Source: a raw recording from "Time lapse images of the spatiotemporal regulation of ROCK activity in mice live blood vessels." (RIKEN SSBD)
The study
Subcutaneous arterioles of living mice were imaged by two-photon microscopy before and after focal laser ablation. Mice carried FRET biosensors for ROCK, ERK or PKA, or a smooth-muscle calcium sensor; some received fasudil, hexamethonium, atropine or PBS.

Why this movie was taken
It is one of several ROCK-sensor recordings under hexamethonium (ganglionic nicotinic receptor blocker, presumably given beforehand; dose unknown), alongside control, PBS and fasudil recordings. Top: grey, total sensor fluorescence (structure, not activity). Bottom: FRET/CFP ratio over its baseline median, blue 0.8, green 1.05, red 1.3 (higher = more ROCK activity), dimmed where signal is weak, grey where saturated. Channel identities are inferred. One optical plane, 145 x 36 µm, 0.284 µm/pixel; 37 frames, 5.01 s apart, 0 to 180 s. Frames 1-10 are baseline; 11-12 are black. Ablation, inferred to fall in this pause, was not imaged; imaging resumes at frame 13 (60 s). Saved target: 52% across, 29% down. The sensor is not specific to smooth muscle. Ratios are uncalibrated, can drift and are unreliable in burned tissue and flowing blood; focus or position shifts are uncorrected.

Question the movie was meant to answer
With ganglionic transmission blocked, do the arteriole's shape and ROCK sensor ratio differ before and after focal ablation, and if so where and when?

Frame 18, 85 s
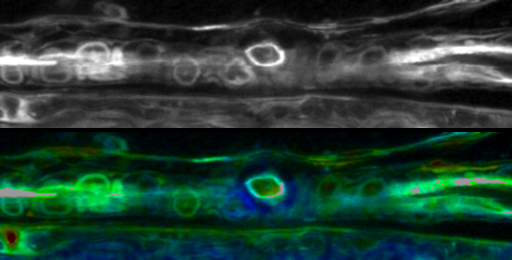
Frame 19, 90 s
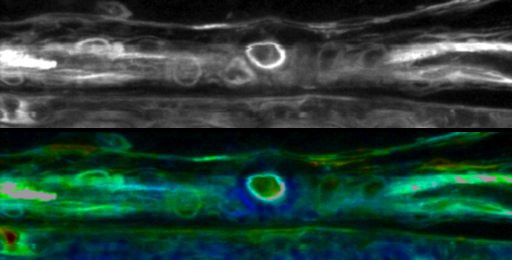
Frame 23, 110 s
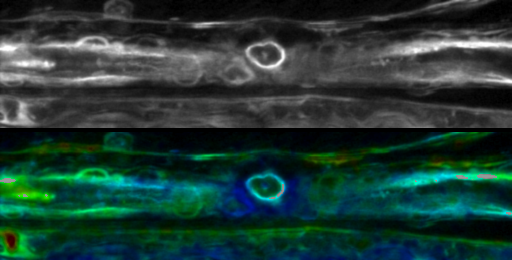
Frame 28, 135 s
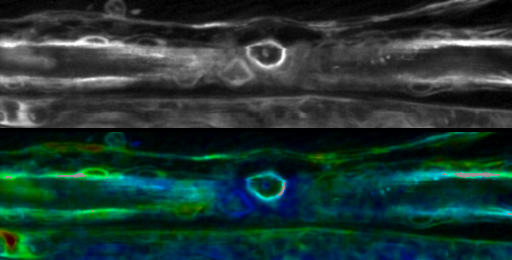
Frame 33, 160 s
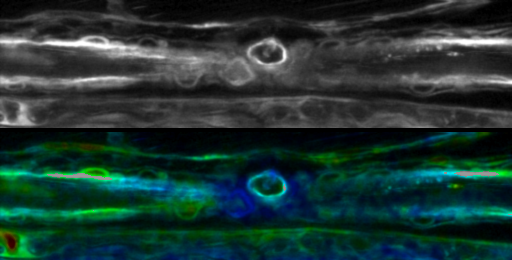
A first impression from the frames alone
The low-ratio zone seems to spread outward from the wound along the wall over about a minute. Seen: at 60-65 s low ratio hugs the wound rim. Later it covers a wider stretch, and inner wall strands on both flanks become low by about 90-140 s while the far late-opening end stays near baseline. The neighbouring vessel does not follow. Burned tissue alone should be fixed in size. Inference: candidates are a real ROCK fall in relaxing muscle, spreading acidification or energy loss affecting the sensor, sensor leaking from damaged cells, or thinning wall that changes background.

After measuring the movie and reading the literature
Low sensor zone widens around arteriole laser wound
After a laser burn to a small artery in a living mouse, the zone of low ROCK-sensor signal around the wound widened for about a minute and then stopped; whether this is a real fall in the enzyme or a sign of injured cells cannot be told from these movies.

A focal laser burn made this arteriole clamp shut and then slowly reopen. The first reader thought the low ROCK-sensor zone around the wound spread outward over about a minute. The widening is there. The area with a ratio below 0.90 grew from 85 to about 347 square micrometres between 60 and 130 s, then levelled off. In pixels of equal brightness, tissue 6-10 um right of the burn fell 0.08 below baseline at once and 0.16 later; tissue 22-44 um away began slightly above baseline and ended 0.08 below. Neighbouring tissue did not follow.

'Spreading' is only partly right. Arrival is ordered by distance within roughly 35 um; farther right the wall falls almost together at 90-110 s, while the vessel reopens, and no ordering remains over the flank. Relaxation, overlapping walls or a focus shift seen over those seconds could produce some of that distant part. One uncorrected optical plane makes this a real concern, though it cannot easily explain the near-wound drop at matched brightness.

I then measured both walls in all six movies at 12-45 um. The injured wall ended below baseline on 10 of 12 flanks and lower than the facing wall on 10 of 12. It fell progressively on 7 of 12, in 4 of 6 movies. The strict pattern, a progressive fall in the injured wall with the facing wall spared, holds on only 5 of 12 flanks in 3 movies: the second hexamethonium movie, PBS and control. The main movie fails it: both walls fall, and on the right the facing wall falls more. In the second hexamethonium movie the strand kept falling after its lumen opened, the 0.93 contour moving from about 32 to 48 um. Since control and PBS share the fall, hexamethonium is not needed.

Two movies go against it. Hexamethonium 5c shows little decline. In the fasudil movie one injured flank was low at once and partly recovered, and most walls rose despite the ROCK inhibitor, so the ratio should not be read as ROCK alone.

The cause is untested. Lower ROCK activity, ATP loss, acidification quenching YFP, or ion overload would all fit; cell type is inferred only from the strand's shape. The source paper was not found, and its record is silent. The nearest opened work is an endothelial calcium wave after laser injury, reaching about 200 um; YFP-sensor sensitivity to pH under energy stress is known. A slower, shorter fall in a ROCK-sensor ratio was not found in print. Raw channels, a phosphorylation-dead sensor and a pH sensor would decide.

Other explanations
1. Acidification, energy loss or ion overload in damaged or coupled cells (about 40%, largest single candidate). For: lowest at the wound; in 8f strand intensity and ratio fall together (0.64 to 0.46; 0.906 to 0.864), as YFP quenching could give. Against: a stretching wall also dims; no pH or dead sensor.
2. Real ROCK decline in relaxing muscle (about 20% as main cause; may dominate on the far right here). For: ratio +0.02 to +0.03 in bright pixels on the right while constricted, falling as the lumen opens at about 75-145 s; both walls fall. Against: in 8f, control and PBS the opposite wall reopens too and stays at or above baseline.
3. Changed composition, background or focus (about 25%). For: walls overlap when constricted and separate later; one uncorrected optical plane; plane shift over the same period; some 0.02-0.05 of the far change could come from this. Against: 0.08-0.16 near the wound persists at matched intensity; 8f continues at stable geometry; neighbour ratio flat.
4. Sensor leaking out (about 10%). For: dimming. Against: the strand stays sharp and leakage alone need not alter a ratio.
5. Bleaching or whole-field drift (<5%). Neighbour and baseline flat.

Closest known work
Nearest opened: PMC13738708 (abstract only). Single-cell laser injury of endothelium gives a calcium wave that stops about 200 um away, with a distinct carbenoxolone-sensitive first ring, and constriction with bidirectional waves in vivo. Same: bounded lengthwise response to focal vessel injury. Left as new: a slower (about a minute), shorter (tens of um) fall of a ROCK-sensor ratio.
PMC8471286 (opened): YFP-based FRET sensors respond to pH in oxygen-glucose deprivation, checked with a null sensor; under 20% of the ATP-sensor change was pH. Same: the chief rival. Differs: cultured cells, other sensor.
PMC11548655 (passages opened): RhoKAR; calcium raises ROCK in fibroblasts, so a calcium wave alone would predict a rise. Different sensor, no vessel.
PMC13616743 (passages opened): cGMP FRET in live arterioles, no ablation found in the passages read.
PMC7383902 (passages opened): review of intravital FRET; no arteriole ablation in the passages.
PMC4188025, PMC11406265 (not opened): arteriolar muscle calcium by FRET; vessel constriction after capillary laser injury.

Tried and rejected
Constant-width burn: rejected, area grows about fourfold then stops. Whole-field drift: rejected, neighbour flat. Intensity dependence as sole cause: rejected by matched bins. Travelling front across the field: not supported. One-walled fall in the main movie: not supported at 12-45 um. Need for hexamethonium: rejected, since control and PBS show progressive falls. Ratio fall against reopening time: inconclusive, as the lumen detector often fired at the first post-ablation frame. Area in the control movie: unusable, baseline area 80 um2. Wall splitting by intensity minimum near the wound, where no lumen is open, is unreliable, and saturated columns left gaps in 5c.

